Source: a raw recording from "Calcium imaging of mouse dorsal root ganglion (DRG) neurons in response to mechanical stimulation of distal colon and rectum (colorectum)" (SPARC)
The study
The authors record calcium signals from mouse dorsal root ganglion (DRG) neurons while stimulating the attached distal colon and rectum mechanically or chemically, to characterise its sensory neurons and locate them in thoracolumbar and lumbosacral ganglia.

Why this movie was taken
It is one of many recordings across ganglia, mice and stimuli, not chosen for what it shows. It films an L6 DRG of a female mouse (29.7 weeks, saline group), ex vivo and still connected to the colorectum. VGLUT2 sensory neurons express GCaMP6f (brighter when calcium rises); widefield. The stimulus, inferred from the file name, is probably graded distension (steps from 15 to 60 mmHg); onset times are not recorded. Top: fluorescence as deposited, reduced in size. Bottom: same field, aligned, each spot's rise over its baseline relative to its surroundings (black none, white 4%), lightly smoothed in space and time; field-wide changes are hidden, and focus shifts, movement or debris can light it up. Rings or crescents appearing there when tissue shifts are probably dust on the optics. 175 frames, about 35 s (timed from this mouse's other recordings); one frame in 12 kept, so brief events can be missed. Scale not recorded. Only a small share of a ganglion's neurons serve the colon.

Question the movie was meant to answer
Do any neurons in this ganglion change their calcium signal during colorectal stimulation, and if so, which and when?

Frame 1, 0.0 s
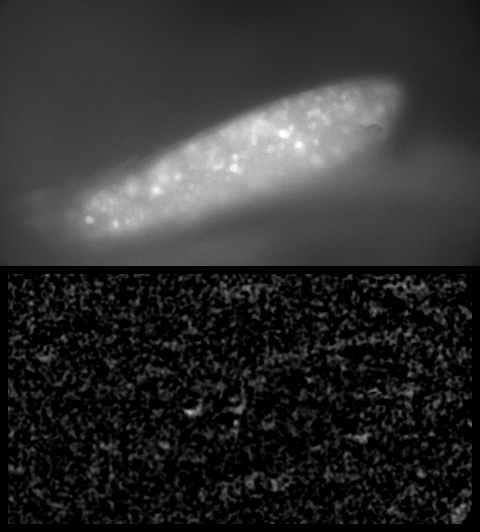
This L6 dorsal root ganglion holds the cell bodies of sensory neurons, each sending one axon branch to the periphery and another toward the spinal cord. Most serve other targets, and only a minority reach the distal colon and rectum, through the pelvic nerve at this level. In those afferents, stretch of the gut wall is known to open mechanosensitive channels in the endings. If the depolarisation reaches threshold, spikes travel up the axon and can invade the soma, where voltage-gated calcium channels open and GCaMP6f brightens within a fraction of a second, then fades more slowly as calcium is cleared. Probable graded distension would therefore test which somata are recruited, and at what pressure.

At the start the ganglion looks quiet. VGLUT2 neurons appear as packed round somata, a few much brighter than the rest, but steady brightness mixes GCaMP6f expression, resting calcium and depth, so it does not mark firing. The rise-over-baseline map is mostly noise-level speckle. Its slightly stronger patches, near the ganglion's margins and beside a mid-ganglion cluster of bright somata, are faint and irregular rather than soma-shaped, so slight tissue movement explains them at least as well as calcium entry. No neuron can yet be called active.

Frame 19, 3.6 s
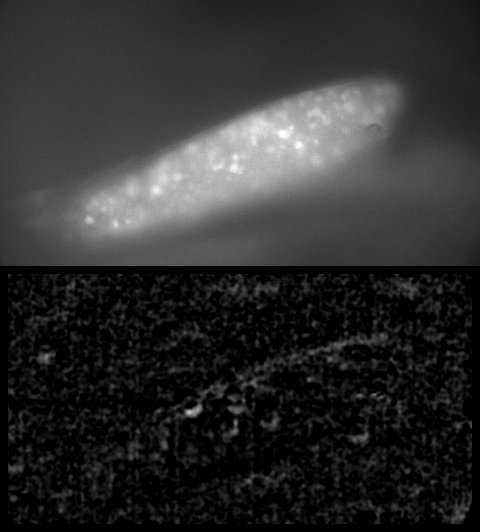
The ganglion is at rest and no VGLUT2 neuron shows a convincing calcium rise. The tissue holds its position throughout this interval, so nothing yet suggests that the attached colorectum is being loaded. A thin line along the upper margin, clear from about 0.6 s, and the steady crescents mean that this resting position differs from the one the movie's baseline mostly samples. An edge or a dust ring then stands out without any calcium entry, which should instead fill a soma, rise and decay.

The crescents argue against firing because they keep their place and strength, and some lie off the ganglion. The brightest overlies a soma near the upper margin, so a small constant offset there must not be read as activity. The flickering arc at the ganglion's far end sits on surface debris, which slides slightly over the tissue. A compact spot toward the lower margin flickers at about 0.5 and 1.4 s, too weak and brief to call. Any colorectal afferents here are silent, below detection or not yet stimulated.

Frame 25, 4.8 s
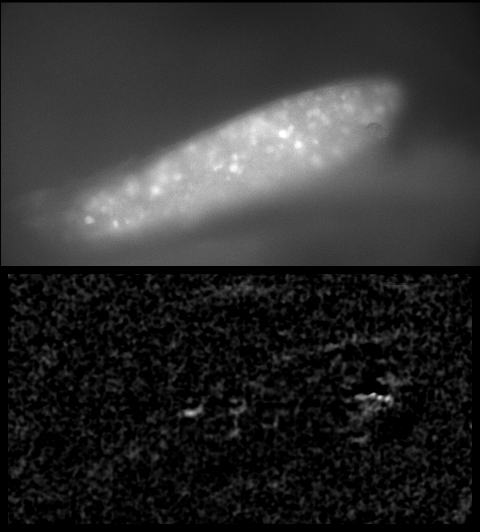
The ganglion is being pulled out of its resting position for the first time, probably because the colorectum has just been distended. The pull starts at about 4.5 s and is nearly complete by 4.8 s. Other recordings of this same ganglion move at the same moment, as expected of a programmed stimulus rather than settling or bath flow. In a closely matching preparation distension is given as 5 s steps of 15, 30, 45 and 60 mmHg (PMC6513768), so this is probably the 15 mmHg step.

No VGLUT2 neuron shows a convincing calcium rise yet. The line along the upper margin fades and several crescents weaken, because the tissue has moved relative to fixed dust. The mark near the upper margin at mid-length is still the crescent seen since the start and has not grown.

The strongest new signal, a beaded line on the far-end debris with a diffuse patch beneath it and dark flanks, fits debris sliding over the tissue as the pull begins. It lacks a soma's rounded, filled shape. If stretch-sensitive afferents are present, their somata should brighten within the next moments.

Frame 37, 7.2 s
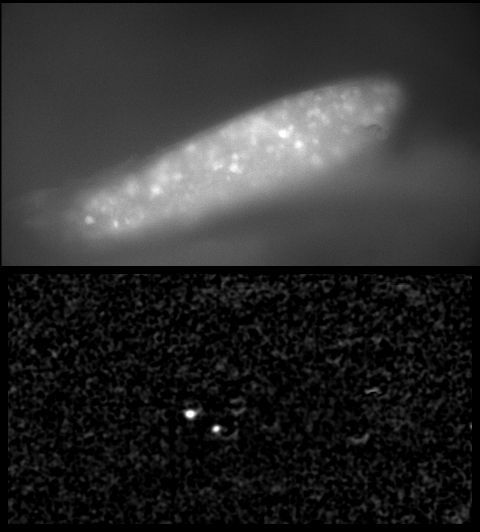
Two VGLUT2 neurons have probably fired about half a second after the colorectum began to be loaded, the first convincing responses in this ganglion. One lies near the upper margin at mid-length; a filled, soma-sized signal replaces the steady crescent there between 5.0 and 5.4 s. The other, beside the mid-ganglion bright cluster, emerges at 5.0-5.2 s and is clear by 5.4 s. In the raw image they brighten by roughly 3% and 4%, and they climb for about a second and stay bright to 7.2 s while the ganglion holds nearly still in its new position. Movement therefore does not explain them.

Persistence suggests repeated spiking sustaining calcium entry, though slow clearance could contribute and the 4% ceiling may hide decay. A third, weaker spot toward the lower margin appears at 5.0 s, is clearest at 5.2-5.8 s and is gone by 6.2 s. It brightens in the raw image too, so it is probably a neuron firing a brief burst.

The latency and shared start fit a first distension step recruiting colorectal afferents at low pressure, which would make the two sustained cells low-threshold, although the pressure itself is not recorded.

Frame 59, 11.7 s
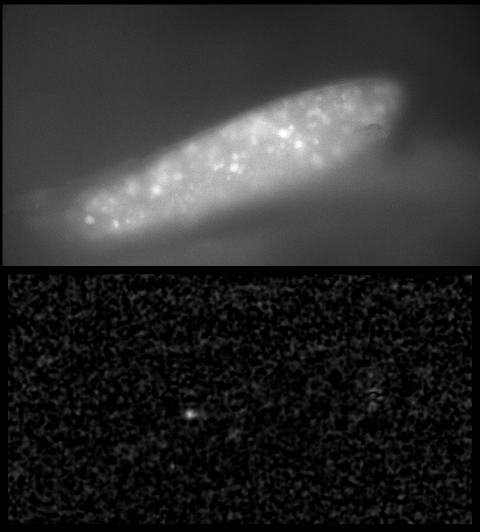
Both responding VGLUT2 neurons let their calcium fall, but at different points of the load. The one beside the mid-ganglion bright cluster dims from 8.6 s, while the ganglion is still held in its pulled position, and is undetectable by 9.7 s. The one near the upper margin stays strong until the ganglion springs partly back at about 9.4 s, then dims over the next second and a half to a low at 11.1-11.5 s.

The first cell probably adapted before the pressure was released. Its quick loss shows that its calcium can clear in about a second, so its plateau reflects continued spiking more than slow removal. The second cell kept firing through the 5 s hold, and its fall after release fits an afferent following wall tension. Dust over its soma leaves its true resting level uncertain.

The debris arc flares near 8.0 and 10.3 s without new soma-shaped signals, so debris movement does not mimic these responses. At about 11.0 s the ganglion is pulled a second time, slightly farther than before, probably the next distension step; no further neuron is clearly recruited by 11.7 s.

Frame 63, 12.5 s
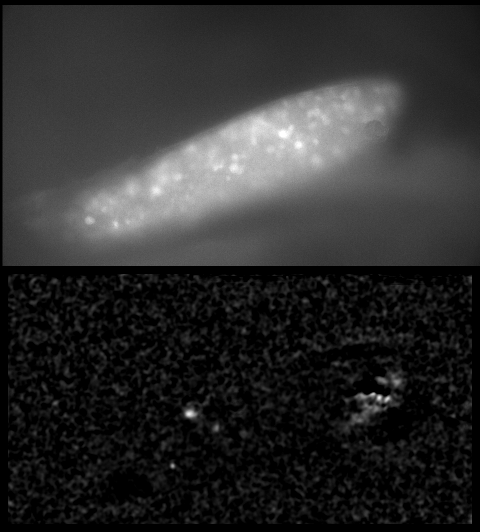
The VGLUT2 neuron near the upper margin is firing again under the second load. Its calcium, low at 11.1-11.7 s, climbs back by 12.3 s to about three quarters of its first peak in the rise map, and its soma brightens by about 1% in the raw image. This begins nearly a second after the ganglion was pulled at about 11.0 s and held, so it fits a second distension step re-exciting the same afferent, more weakly than the first.

A compact spot appears beside the mid-ganglion bright cluster at 12.3 s and is clearer at 12.5 s, where the second neuron lay. The ganglion is hardly moving now, so renewed firing explains it better than a shift of a bright soma, though it is still faint.

The beaded line and dark areas that return at the far end from 12.1 s come from debris sliding over the tissue, not from a new pull on the ganglion. A tiny compact point toward the lower margin has grown steadily since about 11.5 s. It is smaller than the responding somata, so it stays unassigned, but its slow growth during a held load could be a small neuron firing tonically.

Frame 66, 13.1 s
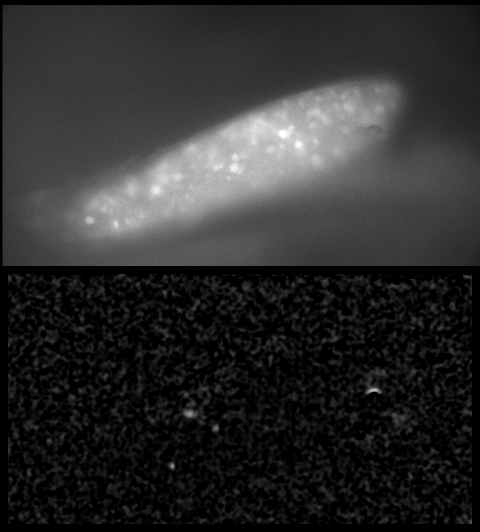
The VGLUT2 neuron beside the mid-ganglion bright cluster has probably been re-recruited, modestly. Its compact signal strengthens slightly by 12.7 s and then holds to 13.1 s while the ganglion keeps its pulled position and the debris pattern at the far end collapses. Calcium entry from renewed spiking fits this better than a passing shift, though the signal stays well below its first response.

The neuron near the upper margin does the reverse: it is strong through 12.7 s, then dims to roughly half by 13.1 s. Its spiking has probably slowed under a load that has not been released, as in adaptation, letting clearance outpace entry. Two afferents under the same pull are therefore changing in opposite directions, which no shared movement would produce.

The tiny point toward the lower margin persists at about the same strength, making a small active soma more plausible but not established. The far-end crescent accompanies a change in the debris's outline, so it is not a neuron. With tissue position held for about two seconds, a maintained distension step remains the likeliest drive for both cells.

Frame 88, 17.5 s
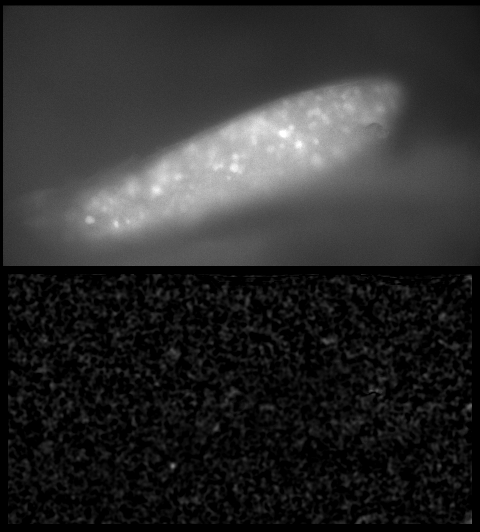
The VGLUT2 neuron beside the mid-ganglion bright cluster intensifies its firing late in the second load, now without its partner. Its calcium never fully clears: it holds at a low level from 13.3 to 14.9 s, climbs from 15.1 s, is strongest at 15.7 s, weakens by 16.7 s and is almost gone by 17.5 s. Low-level spiking followed by a stronger burst fits this better than a single event. The ganglion springs partly back at about 16.0 s, so the burst starts before release and its calcium is cleared in the second or so after it.

The neuron near the upper margin sinks to baseline by 14.5 s while the ganglion is still held, so it has probably adapted. The two cells thus encode the same load differently, one fading as the other builds up. Different receptive fields or a slow rise in wall tension could cause this; a gut contraction is less likely if nifedipine is in the bath, as in a closely matching preparation (PMC6513768).

The tiny point toward the lower margin stays nearly constant through hold and release. It does not track the ganglion's return, so tonic firing of a small soma is possible, with a focus effect as the rival.

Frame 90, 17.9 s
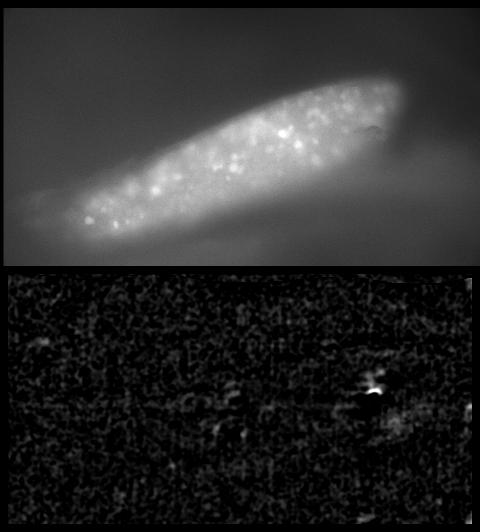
The ganglion has been pulled a third time, farther than in either earlier pull, but no VGLUT2 neuron yet shows a convincing calcium rise. The displacement develops between 17.3 and 17.7 s and then holds, as expected of the next, higher distension step. The debris arc at the far end brightens at the same time and darkens the tissue beneath it, while the diffuse patch beyond lacks a soma's outline; this is debris sliding over the tissue.

A faint compact spot lies beside the mid-ganglion bright cluster at 17.7 s and is slightly clearer at 17.9 s. It could be the start of renewed firing in the repeatedly active neuron, which would be an early response to the new load. Another weak mark appears nearby with it, however, so the abrupt shift of bright somata remains a rival. If it strengthens while the tissue holds still, firing becomes likelier.

The tiny point toward the lower margin dims only slightly through this large displacement, so it does not behave as a simple position artefact. The neuron near the upper margin shows no filled signal.

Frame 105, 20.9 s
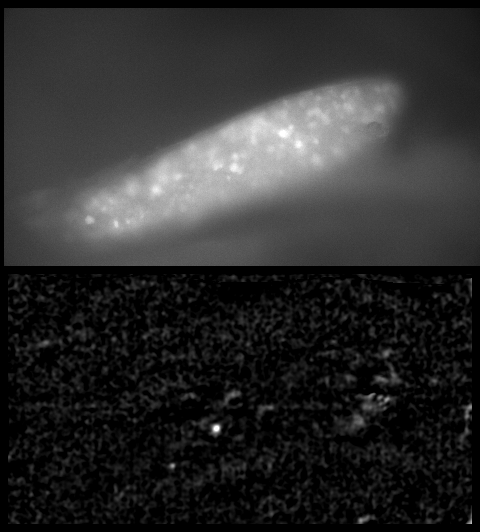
The VGLUT2 neuron beside the mid-ganglion bright cluster is firing again, in a sustained way, under the third and larger load. The faint spot at 17.9 s becomes a bright, compact soma-sized signal by 18.5 s, strengthens by 18.9 s and holds through 20.9 s, and the soma rises by roughly 4% in the raw image. Because this cell's calcium has cleared within about a second before, more than 2 s of signal suggests continuing spikes rather than slow removal, though the 4% ceiling may hide changes near the peak.

Movement does not explain it. The ganglion holds one position throughout, and the soma keeps brightening while the far-end debris arc fades, flares and changes shape. A maintained distension step is the likeliest drive, and this is the cell's strongest and steadiest response so far.

The upper-margin neuron shows no rise, although dust now overlies its site and could hide a small one. Having answered the first two loads, it may be adapted or desensitised. The tiny point toward the lower margin stays elevated and fairly steady alongside, as a tonically firing small soma might.

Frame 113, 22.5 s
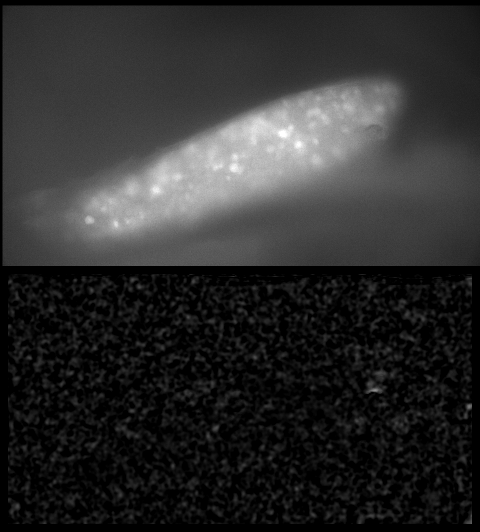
The VGLUT2 neuron beside the mid-ganglion bright cluster has probably stopped its sustained firing and is clearing its calcium. Its signal holds through 21.3 s, dims by 21.5 s, is weak by 21.9 s and is nearly lost in the noise by 22.5 s. This smooth fall over about a second fits calcium removal after spiking stops or slows sharply, and the response lasted about 3.5 s.

The order helps separate firing from load: the soma dims from 21.5 s, while the ganglion is still held in its pulled position, and the tissue springs back only between 22.3 and 22.7 s. The afferent therefore probably adapted before release, as it did near the end of the first load. The far-end debris and dust crescents change at the return, as expected of position effects.

The tiny point toward the lower margin starts to fade at about 22.1 s, just before the return, and is faint by 22.5 s. Its loss around release could mean a small load-sensitive soma falling silent, but position or focus cannot be excluded. The upper-margin neuron remains silent, and the ganglion is quiet again.

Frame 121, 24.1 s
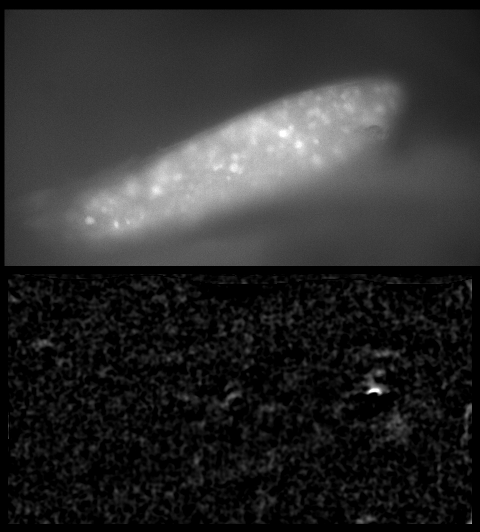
A VGLUT2 neuron toward the lower margin probably fires in the pause between loads. Its compact spot is new at 23.5 s, strongest at 23.7 s and still present at 24.1 s, and its soma brightens by roughly 1 to 2% in the raw image. The ganglion lies still in its partly relaxed position until about 24.0 s, so neither movement nor distension triggered it. It is a separate cell from the tiny point nearby, which is near baseline now. This is probably ongoing activity, or a delayed after-effect of the earlier loads.

At about 24.0 s the ganglion is pulled a fourth time, the farthest yet and probably the highest distension step. The earlier build-up of the far-end debris arc, from 23.3 s, is debris sliding over tissue and does not mark this onset. The curved mark that appears at mid-length at 24.1 s fits displaced dust better than calcium filling a soma.

The repeatedly active neuron beside the mid-ganglion bright cluster shows no compact signal yet, and the upper-margin neuron none either. Earlier recruitment took half a second or more to become clear, so a response could still follow.

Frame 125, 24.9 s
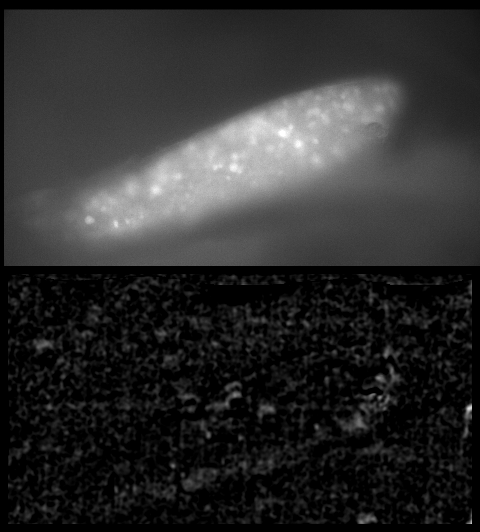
The two earlier responders stay silent through the first second of the fourth and largest load. The ganglion is held steady after its pull at 24.0 s, so the changes at the far end are local: the debris arc weakens from 24.3 s and is replaced by a broken pattern of fine bright and dark marks, as the debris slides back over the tissue. The diffuse patch beneath it has no soma outline, although an out-of-focus neuron cannot be excluded.

The lower-margin VGLUT2 neuron that fired before the pull keeps a faint signal to 24.5 s and loses it by 24.9 s, as expected of calcium being cleared after a brief burst. The load has therefore not prolonged its firing. The tiny point beside it does the opposite and reappears between 24.7 and 24.9 s, while tissue position is unchanged.

The curved mark at mid-length splits into two arcs, with other partial outlines nearby; their shared timing and unfilled shapes fit dust. A faint band along the lower margin is too extended for one cell. The silence of the repeatedly active neuron is notable, because under the third load it was clear within a second. It may be adapted or desensitised, or out of focus.

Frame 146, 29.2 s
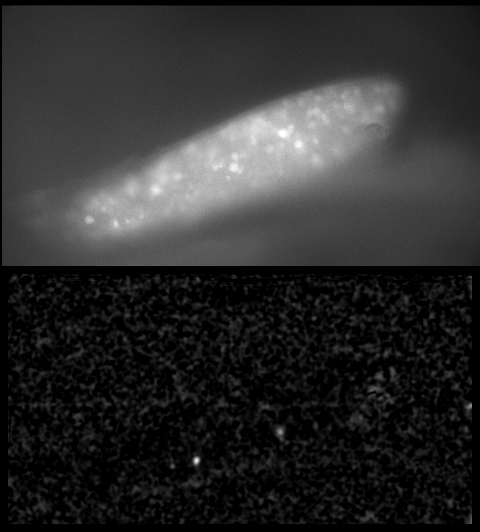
Two VGLUT2 neurons take up calcium late in the fourth load, just before it is released. The one toward the lower margin rises from 28.0 s and is clear by 28.6 s; a weaker, broader one nearer the debris end rises from 28.6 s and is clear by 29.0 s. The ganglion holds its pulled position until 29.0 s and springs back by 29.2 s, so both rises precede release and are not responses to unloading. The return leaves the spots in place while dust and debris patterns nearly vanish.

Neither cell is the repeatedly active neuron, which lies between them and shows only faint, doubtful signals at about 26.8 and 28.0 s. The lower-margin neuron also gave a weaker, brief rise at 25.3-25.7 s, together with a small mark at the upper-margin neuron's site that dust may explain.

The tiny point toward the lower margin is the steadiest signal: it builds up to about 27.2 s, then fades to a trace by 29.2 s. It changes while position is constant, so calcium in a small soma explains it better than displacement, though slow focus drift could contribute. The strongest load thus gives scattered, late responses rather than a prompt volley.

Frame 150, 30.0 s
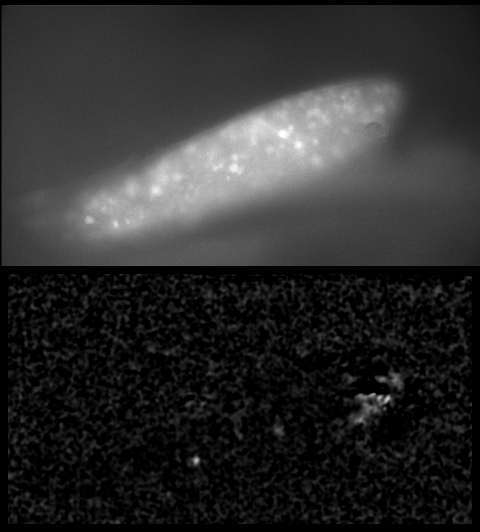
Both late-responding VGLUT2 neurons are now clearing their calcium after the load has been released. The one nearer the debris end loses much of its signal by 29.6 s and is only a faint patch by 30.0 s; the one toward the lower margin peaks at 29.2-29.4 s, just after the ganglion springs back, then fades slowly and remains compact and clear. The falls occur while the ganglion is nearly still, so calcium transients explain them better than tissue shift.

Both rises began before release, so the end of distension did not start them, although the lower-margin cell's peak just after it could include a contribution from unloading. The debris-end cell probably fired a short burst, unlike the multi-second plateaus of the earlier responders. The slower cell may have fired more spikes or still be firing at a low rate without any load on the gut wall.

The debris pattern, with its darkened flank, returns at 29.8 s and strengthens by 30.0 s. This is debris sliding over the tissue, not a new pull on the ganglion, and no further soma responds. The tiny point toward the lower margin disappears soon after release.

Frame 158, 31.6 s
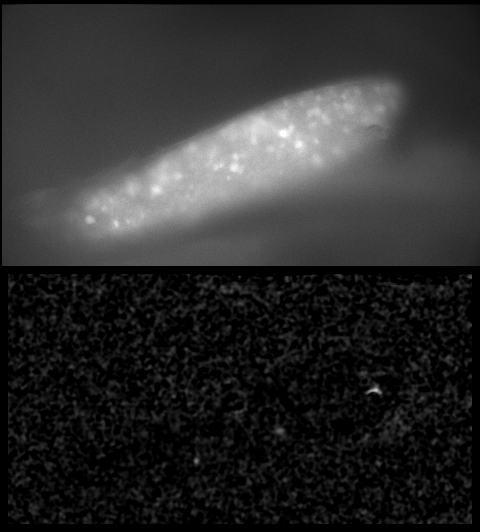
The VGLUT2 neuron nearer the debris end probably fires another brief burst, now with the colorectum apparently unloaded. Its calcium is almost lost in the noise at 30.6-30.8 s, returns faintly at 31.0 s, is compact and clear by 31.4 s, and is slightly weaker at 31.6 s. That rise and early fall resembles its last transient and suggests few spikes.

The lower-margin neuron holds through 30.2 s, is faint by 30.6 s and lost by 30.8 s, then reappears in the same place at 31.6 s. A loss over about half a second fits clearance after firing stops, and its return suggests a new burst.

The ganglion keeps almost the same position throughout; only the far-end debris slides over it, and the crescent there at 31.6 s follows the debris's changed outline. With no new pull, these transients are unlikely to be position effects or direct responses to a distension step. They probably reflect ongoing firing or an after-discharge following the strongest load, though whether these two cells innervate the colorectum at all is not shown. The two responders of the earlier loads stay silent.

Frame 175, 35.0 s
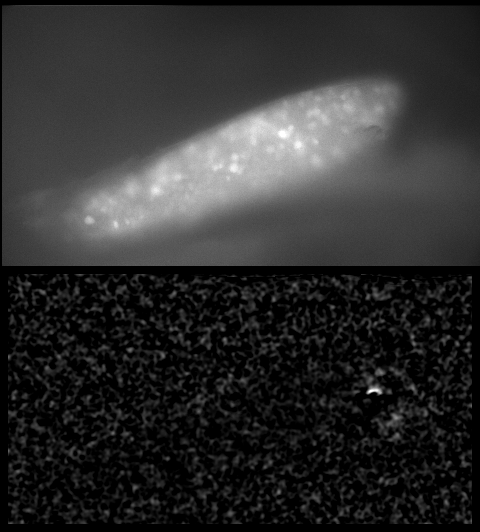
The VGLUT2 neuron toward the lower margin keeps firing in repeated bursts, with no load apparent on the gut. Its burst begun at 31.6 s peaks at 31.8 s and fades to a trace by 32.2-32.8 s. A stronger rise peaks at 33.4 s, dips at 33.8 s, recovers at 34.2 s and fades toward the noise by 35.0 s. Peaks and dips about a second apart suggest grouped spikes, each partly cleared before the next.

The ganglion holds nearly the same position throughout, and the spot waxes and wanes independently of the debris sliding at the far end. Calcium entry is therefore much likelier than a position effect, although focus cannot be wholly excluded. The neuron nearer the debris end fades by 32.2 s and stays essentially silent, so the two can fire independently.

As the recording ends the ganglion has not returned to its first resting position, but it is in the partly relaxed state it took after each pull, and no soma is clearly active. Few neurons responded, as expected if only about 3% of VGLUT2 neurons at these levels serve the colorectum (PMC6513768). The lower-margin cell's firing without a load makes it the least likely of them to be a simple distension reporter.

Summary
DRG somata report what their distant endings do. In colorectal afferents, wall stretch is known to open mechanosensitive channels; spikes that invade the soma let calcium in, and GCaMP6f brightens. Here the ganglion is pulled four times, each time farther, for about 5 s: 4.5-9.4, 11.0-16.0, 17.4-22.4 and 24.0-29.1 s. These are probably the 15, 30, 45 and 60 mmHg steps. Most VGLUT2 neurons stayed at baseline. A neuron near the upper margin and one beside the mid-ganglion bright cluster began firing together at 5.0-5.2 s. The first stayed high until after release, fired again more weakly at about 12-13 s, then fell to baseline. The second fired in three loads (5.0-9.3, 12.3-17 and, most steadily, 17.9-22 s), but not clearly in the fourth. A lower-margin neuron fired in short bursts inside and outside loads (5.0-6.0, 23.5-24.5, 25.3-25.7, 28.0-30.6 and 31.6-34.8 s), and a neuron nearer the debris end at 28.6-30.0 and 31.0-31.8 s. A tiny point near the lower margin, raised at about 11.5-22 and 25-29 s, may be another.

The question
Yes, probably. Two neurons responded to colorectal loading: the upper-margin cell in the first two steps and the mid-ganglion cell in the first three. Their signals are filled, appear in the raw image and change while the ganglion is held still. The stimulus timing is inferred, not recorded. Two other recordings of this ganglion move at the same four times, a recording named as distension in another mouse shows the same graded pattern, a shear-flow recording shows none, and a closely matching preparation used 5 s steps of 15-60 mmHg (PMC6513768). The lower-margin and debris-end cells changed their calcium too, but not in time with the steps. The far-end glow is debris sliding over tissue, and the arcs at mid-length are dust, which also makes the upper-margin cell's resting level uncertain.

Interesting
1. The two responders shared a start at the lowest step, within about 0.6 s, which suggests low thresholds, but then diverged: one faded over successive steps while the other was strongest in the third. They may adapt differently or serve different gut segments. Moderately sure they diverge, unsure why. Test: repeated pressure-logged distensions in varied order, then probing of receptive fields.

2. The mid-ganglion neuron fell before release in the first and third steps and was nearly silent in the fourth, the largest. It may adapt and then desensitise, though a focus change could hide a response. Low to moderate confidence. Test: give the highest pressure first, with a calcium-insensitive reference and full-rate imaging.

3. The lower-margin neuron fired before the fourth step and repeatedly after it, and the debris-end neuron rose before release and again 2 s after it. They could have ongoing activity, after-discharge or non-colonic targets. Low confidence. Test: longer baselines without distension, then cutting the pelvic nerve. Contraction is a weak candidate if nifedipine is in the bath, as in that preparation.

